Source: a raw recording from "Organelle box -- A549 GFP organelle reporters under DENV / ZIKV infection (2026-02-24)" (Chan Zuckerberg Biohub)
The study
Live A549 human lung adenocarcinoma cells, each well carrying one GFP-tagged organelle marker, were imaged in 3D every 6 h on a spinning-disk confocal, either uninfected (two wells) or given Dengue or Zika virus.

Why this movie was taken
It is one of 9 fields of the Zika well (D3) with this marker, in a collection made to compare organelles across conditions; nobody chose it for what it shows. Two grey panels show the same field. Left: GFP-tagged VPS35 (retromer / endosomes), a maximum projection that may not span the cells' whole depth, gamma 0.7; the brightest parts can saturate. Right: label-free phase, one plane, reconstructed from brightfield. 0.352 µm per pixel. Only 4 frames, at 0, 6, 12 and 18 h after the first; filming began a few hours after virus was added (exact delay and dose not given). No channel reports which cells are infected. Cells can move, divide or detach unseen between frames. Contrast is fixed; bleaching, drift and focus are not corrected. Fields of one well may overlap and are not independent replicates.

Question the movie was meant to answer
Do the VPS35 signal and the cells' number, shape or arrangement change over 18 h in a Zika-exposed well, and how does this compare with uninfected and Dengue wells?

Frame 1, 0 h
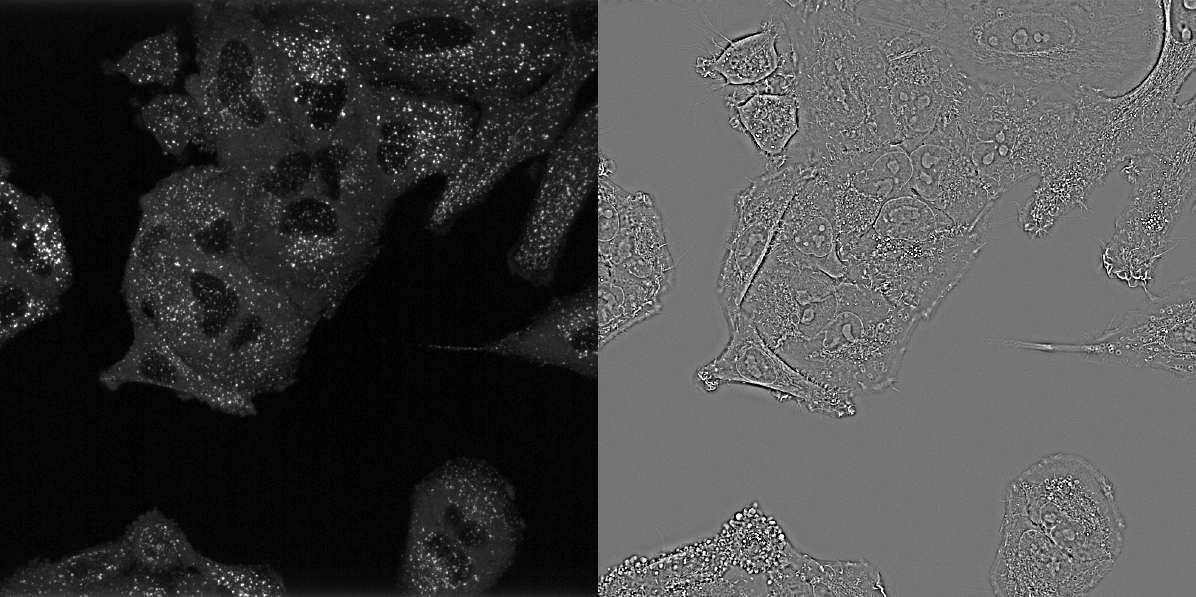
Retromer in these A549 lung carcinoma cells is dividing its time between cytosol and endosomes. VPS35 is the scaffold of its cargo-recognition trimer, known to be recruited by RAB7 and SNX3 to endosomes (PMC6031384), where it helps send receptors back to the Golgi or plasma membrane instead of to lysosomes. The VPS35-GFP here shows both pools: a diffuse cytosolic haze that is weaker over the nuclei, and hundreds of discrete puncta, probably retromer-coated endosomes. They are spread through the cytoplasm but often crowd beside the nucleus, where late endosomes usually gather along microtubules; the few dots over nuclei probably lie above or below them in the projection. Puncta are larger and brighter in some cells, notably the island at the left edge, so endosome load or reporter expression already varies.

Zika virus enters by endocytosis and fuses from acidified endosomes, then replicates on ER membranes, so infection could disturb this sorting system early or indirectly. For now most cells are spread in cohesive islands with clear nuclei and nucleoli, some extending lamellae or a thin process into open space. Two small, compact cells differ, as do cells at the lower edge whose surface is beaded with small round bulges. VPS35 haze fills the bulges at the margin, so they are probably blebs rather than internal vesicles. Neither feature identifies infection. Virus was added hours ago, so this is not an uninfected baseline.

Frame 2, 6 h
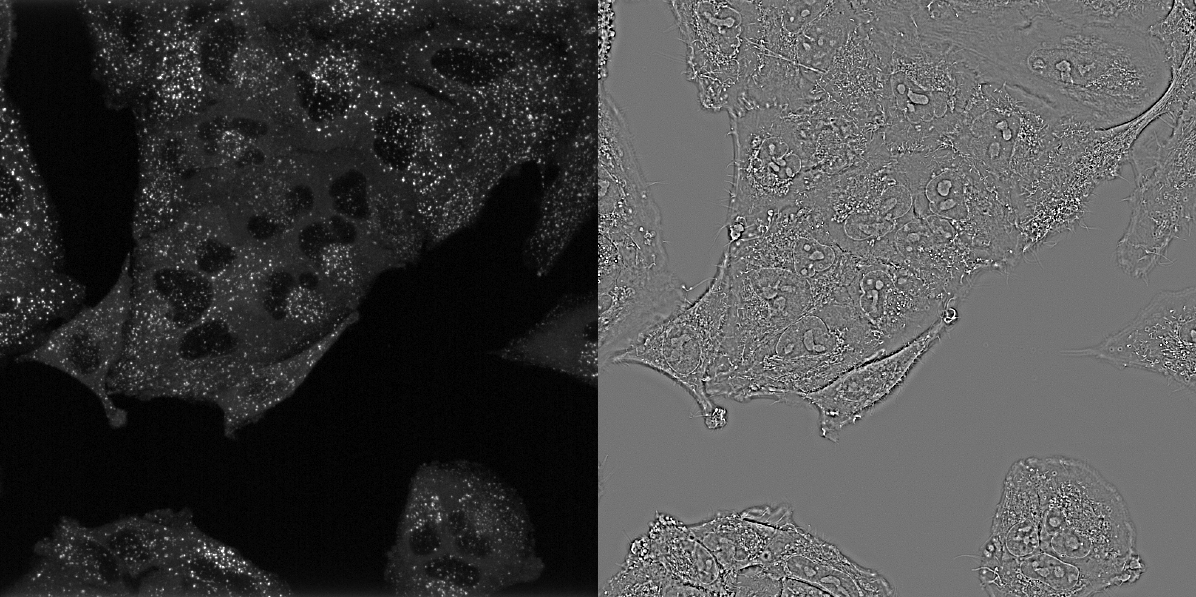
Retromer keeps its endosome-bound pool while these carcinoma cells spread and rearrange: VPS35 is still split between haze and many puncta, with crowded patches beside several nuclei. In a few central cells the nucleus is indented or lobed around such a patch; one has a separate-looking rounded lobe about 7 µm wide. A patch in a nuclear hollow is where the centrosome and late endosomes usually sit, but a separate lobe suggests a misshapen nucleus. The left-edge island has flattened and advanced to touch the main sheet. There its large, clumped puncta give way to more scattered ones, a few ring-like, probably enlarged endosomes with retromer on the rim. Endosome dispersal along microtubules as cells spread could explain this, as could different cells entering view, so it need not be viral.

The two compact cells are no longer separate; they may have joined the sheet, but six hours is too long to trace them. Two cells flank the sheet's lower edge where one elongated cell lay, consistent with division, although none was caught. More dark nuclear profiles are visible, but lobing makes them an unsafe count of cells. The cell at right has shortened its thin process, and the lower cluster has flattened and lost most of its surface blebs. Widespread rounding or detachment, expected of strong cytopathic damage, is absent, which does not exclude infection.

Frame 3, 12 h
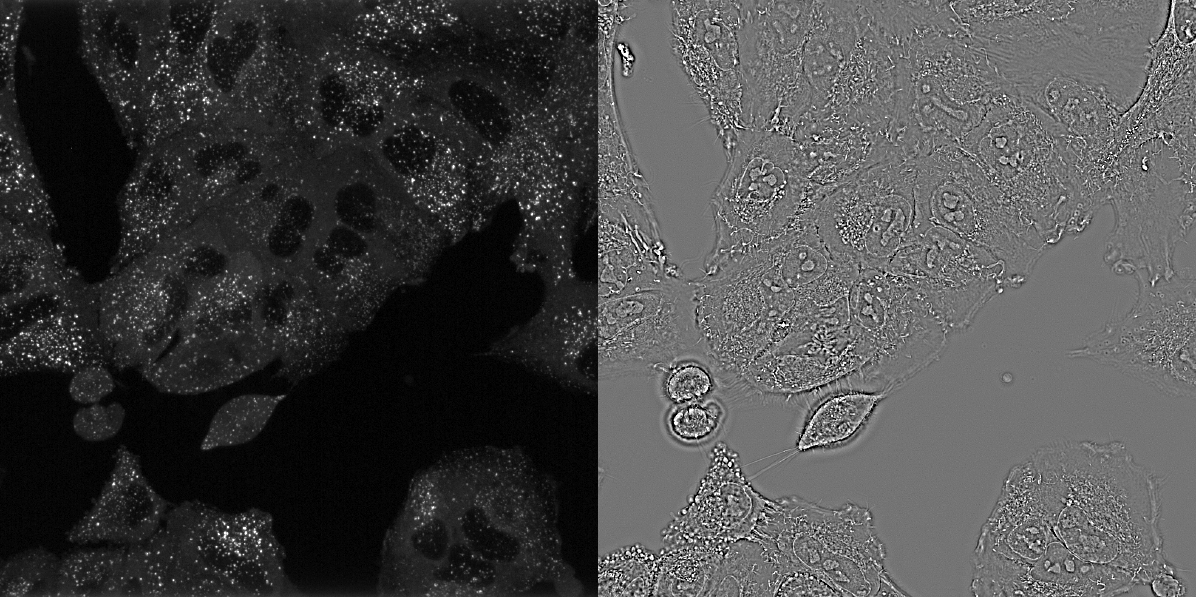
Most of these carcinoma cells keep spreading and closing gaps, while a few at the sheet's lower edge round up. The left island now meets the sheet along a broader front, the right-hand cell has joined its neighbours, and the lower-right island has widened.

Where a spread cell flanked the sheet at 6 h, two compact round cells now sit touching. They are probably daughters in late division: similar in size, they show VPS35 haze throughout with small, scattered puncta and no clear nuclear shadow, as expected when the nuclear envelope is open or just re-forming. Thick, rounded cells could also hide a nucleus in projection, and two dying cells remain possible. The other flanking cell has probably become the detached spindle with thin fibres, either rounding for mitosis or retracting.

Retromer puncta crowd beside several nuclei, including in the left island, so the scattering there at 6 h was not a lasting trend. Local rounding without widespread loss does not identify Zika damage.

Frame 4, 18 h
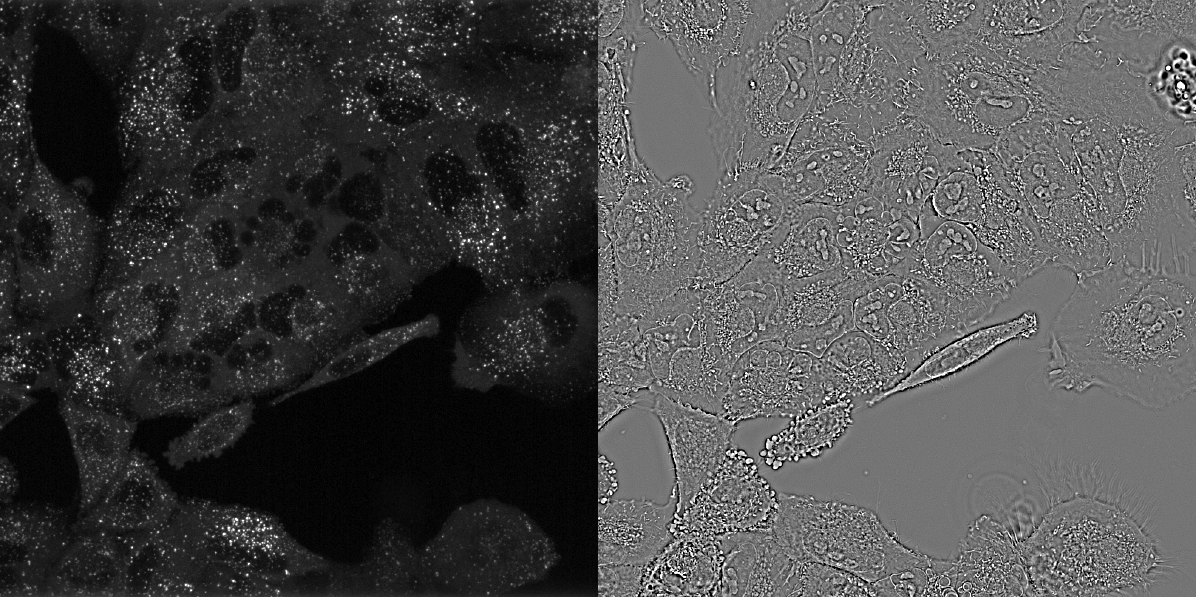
Retromer remains endosome-bound in most of these carcinoma cells as they keep closing gaps and crowding. VPS35 puncta still cluster beside many nuclei, with no field-wide dispersal, although bright puncta are about a fifth sparser per cell area than at the start.

The striking change is in the sheet's centre: several cells hold clusters of rounded, VPS35-poor compartments, roughly 4 to 9 µm wide, one cluster ringed around a patch of puncta. Outlines and nucleolus-like bodies inside many of them mark these as lobed or fragmented nuclei rather than fluid vacuoles. Milder lobing around puncta was already present at 6 and 12 h, so this looks like progression. Faulty division would fit, and Zika causes mitotic errors and micronuclei in neural progenitors (PMC5180086). Pulling by the cytoskeleton would fit too, since Zika can gather microtubules and actin around nuclei (PMC10766649). Neither cause is reported here.

The round pair is gone and a spread cell stands there, favouring late division over death, though tracking is uncertain. The spindle's place is taken by a blebbing cell and a long thin one, perhaps its daughters. Blebs on neighbours could mean respreading or apoptosis. The lower-right island has drawn in or been replaced, leaving probable retraction fibres, and a compact granular body lying on the sheet at right is probably a dying cell. Nothing in the frame shows which cells are infected.

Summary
Retromer sorts receptors out of endosomes, sparing them from lysosomes. VPS35-GFP showed a cytosolic pool and many puncta, probably coated endosomes, often crowded beside nuclei. This two-pool pattern persisted in most cells at every time point, while bright puncta became about a fifth sparser per cell area.

The cells and their nuclei changed more than the endosomes did. Between 0 and 6 h the left island flattened, reached the main sheet and scattered its clumped puncta; by 12 h puncta there were again crowded. By 12 h gaps had narrowed and two touching round cells had appeared, with diffuse VPS35 and few small puncta, probably late in division. At 18 h a spread cell stood near their former place, and a blebbing cell and a long thin cell lay where a spindle had been. Nuclei in the sheet's centre, some already lobed around puncta at 6 h, formed clusters of rounded lobes or fragments by 18 h. The lower-right island had drawn in, and one granular body looked like a dying cell. Growth and migration explain much of this; a viral contribution is possible but not shown.

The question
The VPS35 pattern changed little. Puncta neither disappeared nor moved in one direction, but bright ones fell from about 22 to 17 per 1000 µm² of cell area. They also fell in two other fields of this Zika well (20 to 11, 18 to 13) and in a Dengue field (13 to 9), but not in one field from each uninfected well (18 to 20, 24 to 23). The apparent width of puncta did not change, so focus loss is unlikely. One well per virus, different starting levels and unequal cell mixtures keep this a lead, not a viral effect.

Cells spread over more of the field (about 54% to 80%), as they did in the uninfected fields (73% to nearly 100%, and 61% to 89%), so closing gaps is ordinary A549 behaviour. Cells crossed the edges, so net growth is not measured. Surface blebs also occur in an uninfected field. Widespread cytopathic loss is absent here. That fits work in which wild-type A549 cells kept their confluency for six days after low-dose Zika (PMC7349056), but the dose here is unknown. No marker assigns any change to infected cells.

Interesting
1. Nuclei in central cells became lobed or broken into many rounded pieces, strikingly by 18 h, some around a patch of puncta. Nucleolus-like bodies inside make vacuoles unlikely. Similar many-piece clusters occur in the two other Zika fields checked. The Dengue field has many lobed nuclei; the two uninfected fields show hollowed or two-lobed nuclei but no equally clear cluster. Faulty division or cytoskeletal pulling could produce them. The comparison was by eye and not blinded. DNA and lamin staining with viral NS3 or dsRNA, scored blind, would test it.

2. One cell or small group in the lower cluster had unusually large, crowded puncta at every time point (partly cut off at 0 h), while neighbours stayed sparse. This could be a lasting difference in reporter expression or endosome load. Identity across frames is moderately sure. Faster imaging, with RAB7 or LAMP1 and total VPS35 staining, would test it.

3. At 18 h a domed cell in the lower-right island had dim, diffuse VPS35, no clear nuclear shadow and fibres along its free margin. It may be entering mitosis, retracting under stress, or thick and partly outside the projection. An uninfected field at 18 h holds a cell with fibres and a chromosome-plate-like band, so mitosis can look similar, but no plate is visible here. Confidence is low. Imaging every few minutes with DNA and caspase-3/7 dyes would distinguish these.

